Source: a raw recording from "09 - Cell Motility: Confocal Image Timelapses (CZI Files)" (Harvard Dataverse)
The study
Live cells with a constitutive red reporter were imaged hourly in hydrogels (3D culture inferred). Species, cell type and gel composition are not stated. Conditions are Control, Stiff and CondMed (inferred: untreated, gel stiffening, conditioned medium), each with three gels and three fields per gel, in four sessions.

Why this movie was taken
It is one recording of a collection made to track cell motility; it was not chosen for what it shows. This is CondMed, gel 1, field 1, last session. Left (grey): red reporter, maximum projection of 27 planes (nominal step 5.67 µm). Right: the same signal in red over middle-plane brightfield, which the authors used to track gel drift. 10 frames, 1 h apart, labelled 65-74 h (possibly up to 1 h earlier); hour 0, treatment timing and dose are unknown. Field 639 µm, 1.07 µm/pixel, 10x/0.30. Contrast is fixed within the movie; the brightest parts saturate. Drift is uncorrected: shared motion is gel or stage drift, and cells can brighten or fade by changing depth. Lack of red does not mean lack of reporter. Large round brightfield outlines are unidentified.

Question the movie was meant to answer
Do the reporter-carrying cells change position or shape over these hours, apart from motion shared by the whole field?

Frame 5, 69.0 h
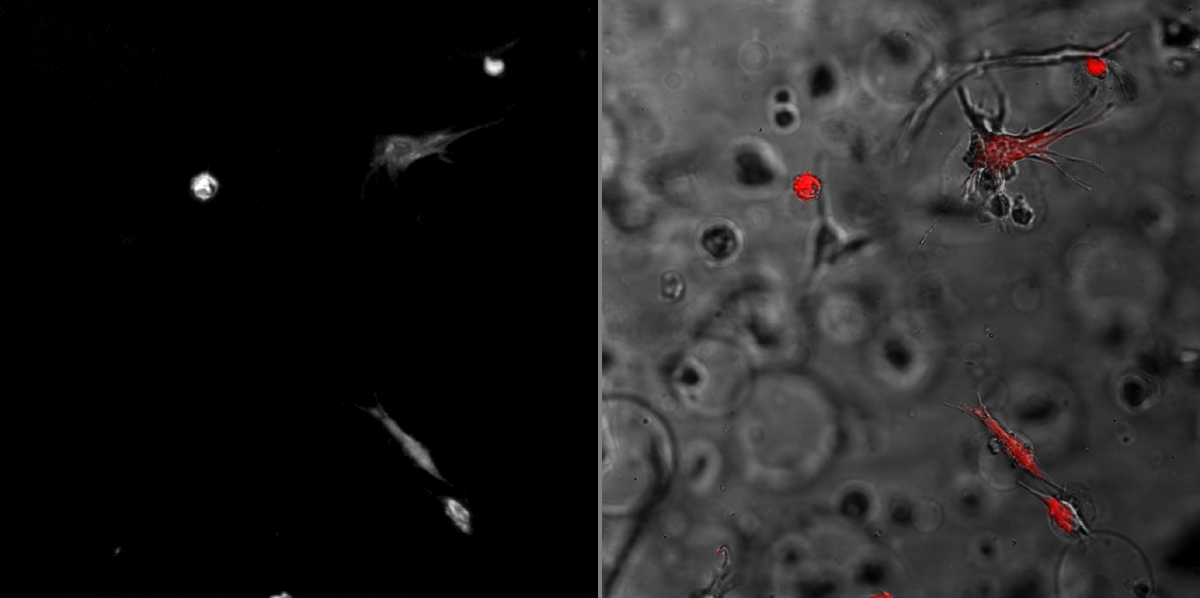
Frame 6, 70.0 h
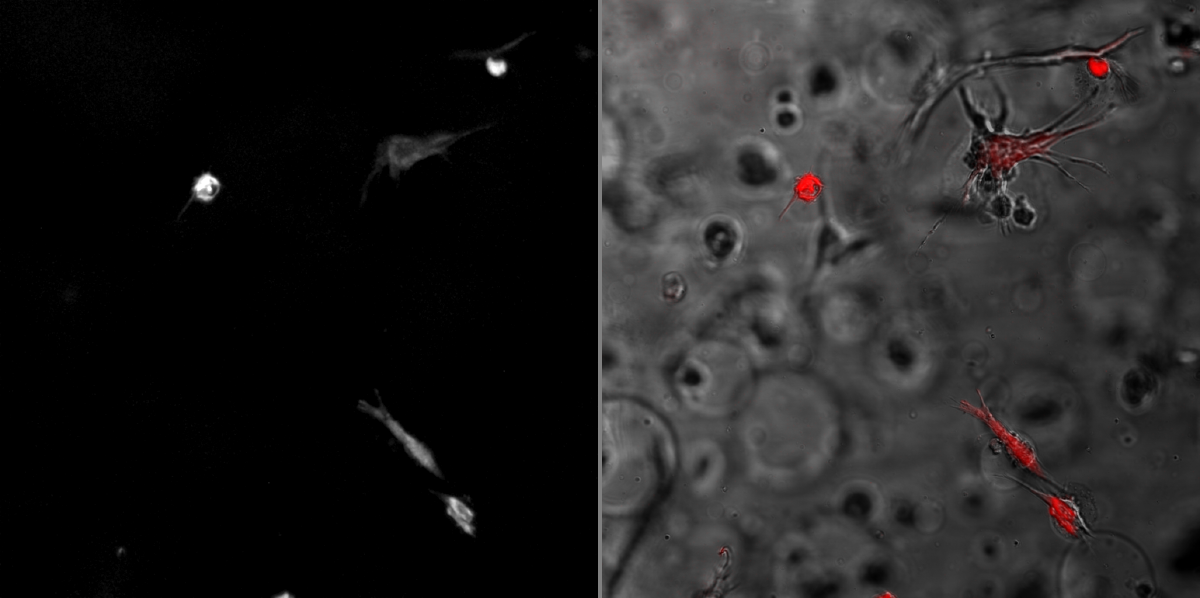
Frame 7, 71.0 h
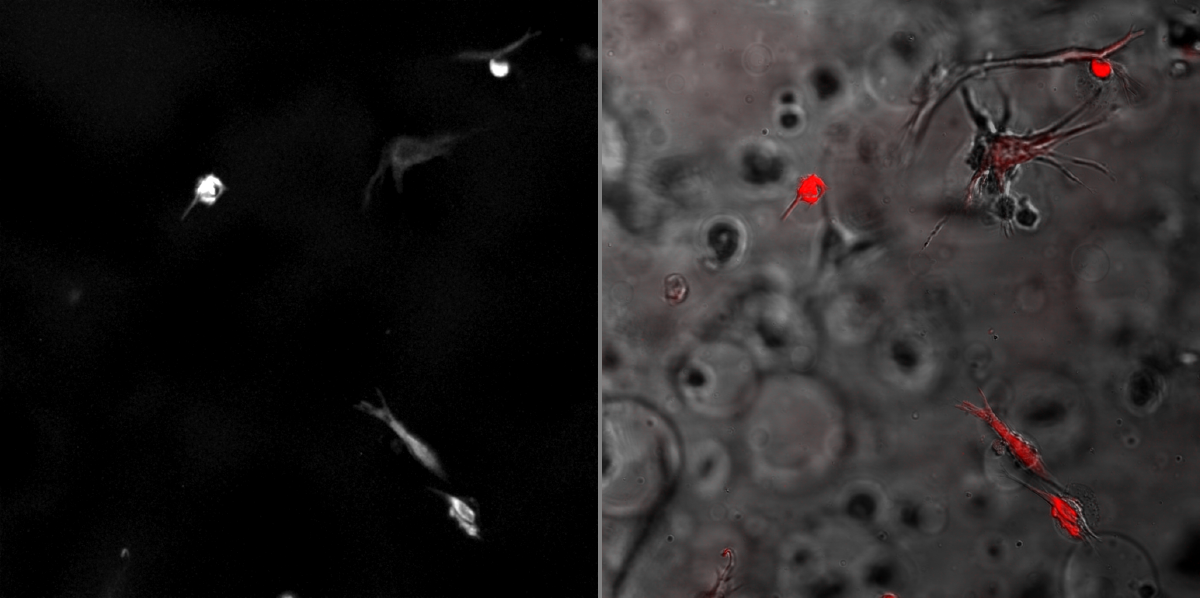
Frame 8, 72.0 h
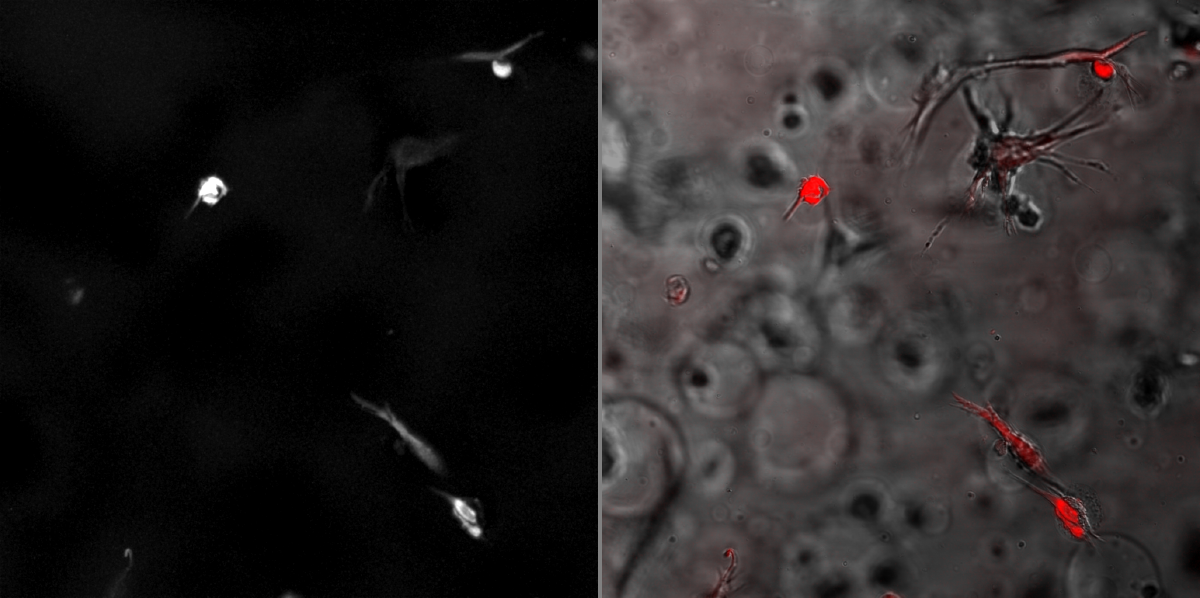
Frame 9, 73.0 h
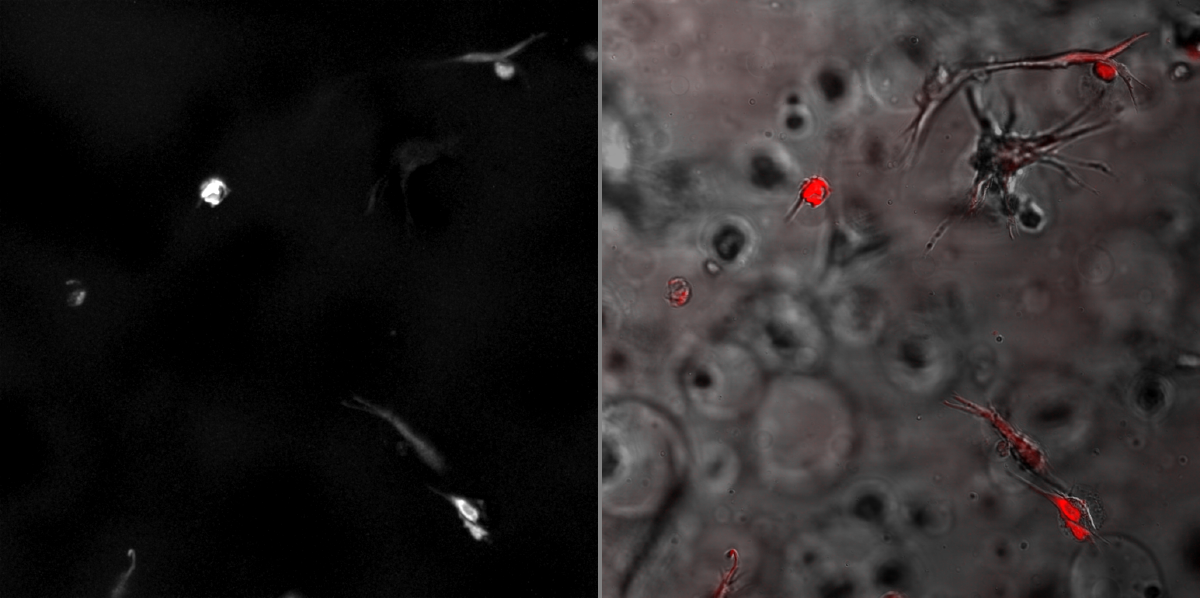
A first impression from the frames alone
A round cell refills an old attachment thread as a thick process, without its body following. Seen: a short forked protrusion at 65 h is no longer visible at 66 h, and only a fine thread on the same line remains. At 70 h a straight process containing reporter, about 30 µm long, lies on that line. By 71-72 h it is clearly thicker in brightfield, and it persists to 74 h. The body stays round and moves only with the shared drift. Known: cells rounded for division can respread along retraction fibres. Inference: a cell in gel may keep an adhesive track for hours and reuse it without dividing. The thickening in brightfield is harder to explain by focus than the appearance of reporter alone.

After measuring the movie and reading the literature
Round gel cell refills an old thread line
One rounded cell in a gel pulled in a short arm, kept a barely visible thread for four hourly frames, and then within an hour pushed out an arm holding its red marker along nearly the same line, to about where the thread ended.

The test that would settle this, comparing single z planes at 66-70 h, could not be run. One added test came out partly against the finding: a strictly radial ridge search picked up the inner thread (top 3-5% of angles) but not its outer part. What follows is one event in one cell.

A spiky round cell carries a short stub with reporter at 65 h, and a faint thread already runs beyond it. An hour later the stub is gone. For four hourly frames brightfield shows only the thread, and no reporter lies along it. At 70 h a straight process with reporter is there, and brightfield shows it to 74 h.

With every frame re-registered on the surrounding gel, fitted thread and process agree within about 1.6 µm and 3-7°. The thread ends about 46-48 µm from the reference body centre (one poor fit at 66 h gave 65 µm), the process at 45-49 µm. It reached full length within one interval and did not grow further.

Could projection or focus have made it? Fluorescence alone could: at 73-74 h the process loses it while still visible in brightfield. Brightfield is a single middle plane, so a process at another depth could look faint. Against this, the ridge is 8-17 in all five late frames and 1.0-1.7 in all five early ones, including 68-69 h with the body near focus, and the surroundings change normally at 69-70 h. I put this rival near 8%.

Two parts of the first reading are not upheld. Later thickening is not established: fluorescence width near the body is flat and brightfield widening coincides with defocus. The body may creep about 3.8 µm toward the tip by 74 h.

Seen: withdrawal, thread, return on nearly the same line. Untested: what the thread is, whether it adheres, and whether it guided the process. Membrane fibre, filopodium-like probe and gel track all remain open.

Of three cells in which I saw a process withdrawn, two re-extended on about the same line (the second by eye and looser) and one did not. Both movies are conditioned medium, but too few cells were scored to link it to treatment.

The record does not mention it and no paper was found. The nearest work opened, PMC7614879, shows daughters respreading along retraction fibres after mitosis; PMC10165398 shows fibres from interphase rounding, with slipping tips. What is left as new is one undivided cell in gel doing something similar.

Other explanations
Percentages are judgements and overlap.
1. Full process already there at 66-69 h at another depth: about 8%. FOR: process fluorescence vanishes at 73-74 h while brightfield still shows it, so fluorescence depends on depth. AGAINST: brightfield shows only a thread at 66-69 h, including when the body is near focus, and a strong process through five later frames; surroundings change normally at 69-70 h (0.954; others 0.941-0.969). Needs planes.
2. Gel fibre, groove or microtrack guiding a fresh protrusion: about 30%. FOR: no reporter in the thread; a neighbour elsewhere leaves a reporter-free tube. AGAINST: line continues the 65 h stub and ends where the process ends.
3. A thin filopodium-like probe maturing into a thick process, stub incidental: about 25%. FOR: thread lay beyond the stub at 65 h. AGAINST: the reporter-containing stub was withdrawn first.
4. Chance alignment with an unrelated faint line: about 7%. FOR: several weak persistent ridges exist around the cell. AGAINST: this angle ranks in the top 3-5% in the inner part, and the ends match.
5. Post-mitotic respreading: under 5%; no division in these frames, none can be excluded before 65 h.
6. The later 'thickening' is defocus plus brightness: about 60% for that sub-claim.

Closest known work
Nearest: PMC7614879 (opened, passages): retraction fibres persist through mitosis and guide daughter respreading into the mother's footprint. Same: fibres left by a rounded cell guide later spreading. Differs: dividing cells, mainly on flat substrates. 
PMC10165398 (opened, passages): interphase cells rounding after Accutase leave retraction fibres, but tips slip; mitotic tips stay. Same: interphase rounding with fibres. Differs: here no detachment treatment, gel, end roughly fixed, process returns.
PMC4589685 (opened, passages): fibre alignment orients protrusions in collagen; cells seldom retrace voids. Differs: no same-cell return along a thread.
PMC3857815 (opened, passages): unstable, retracting secondary protrusions in PEG gels. Differs: no thread reuse in passages read.
PMC8942371 (not opened, abstract): protrusion-retraction cycles with Rac1/RhoA. Differs: not path reuse.
Left as possibly new: one undivided (65-74 h) gel cell returning along its visible thread after at least 4 hourly frames.

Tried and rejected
Drift as cause: rejected by local registration. Sudden focus jump at 69-70 h: not seen. Against or uninformative: strictly radial outer-thread test negative; thread ridge strength below control maximum; 66 h end-point fit off at 65 µm; process-sector change at 69-70 h rms 9.1 versus median 2.2, but another sector reached 14.9, so not selective; body shift of about 3.8 µm by 74 h; no increase in near-body fluorescence width; one withdrawn process elsewhere not reused. Body pixels saturate from 68 h, so brightness ratios were not used. First script failed, rerun.

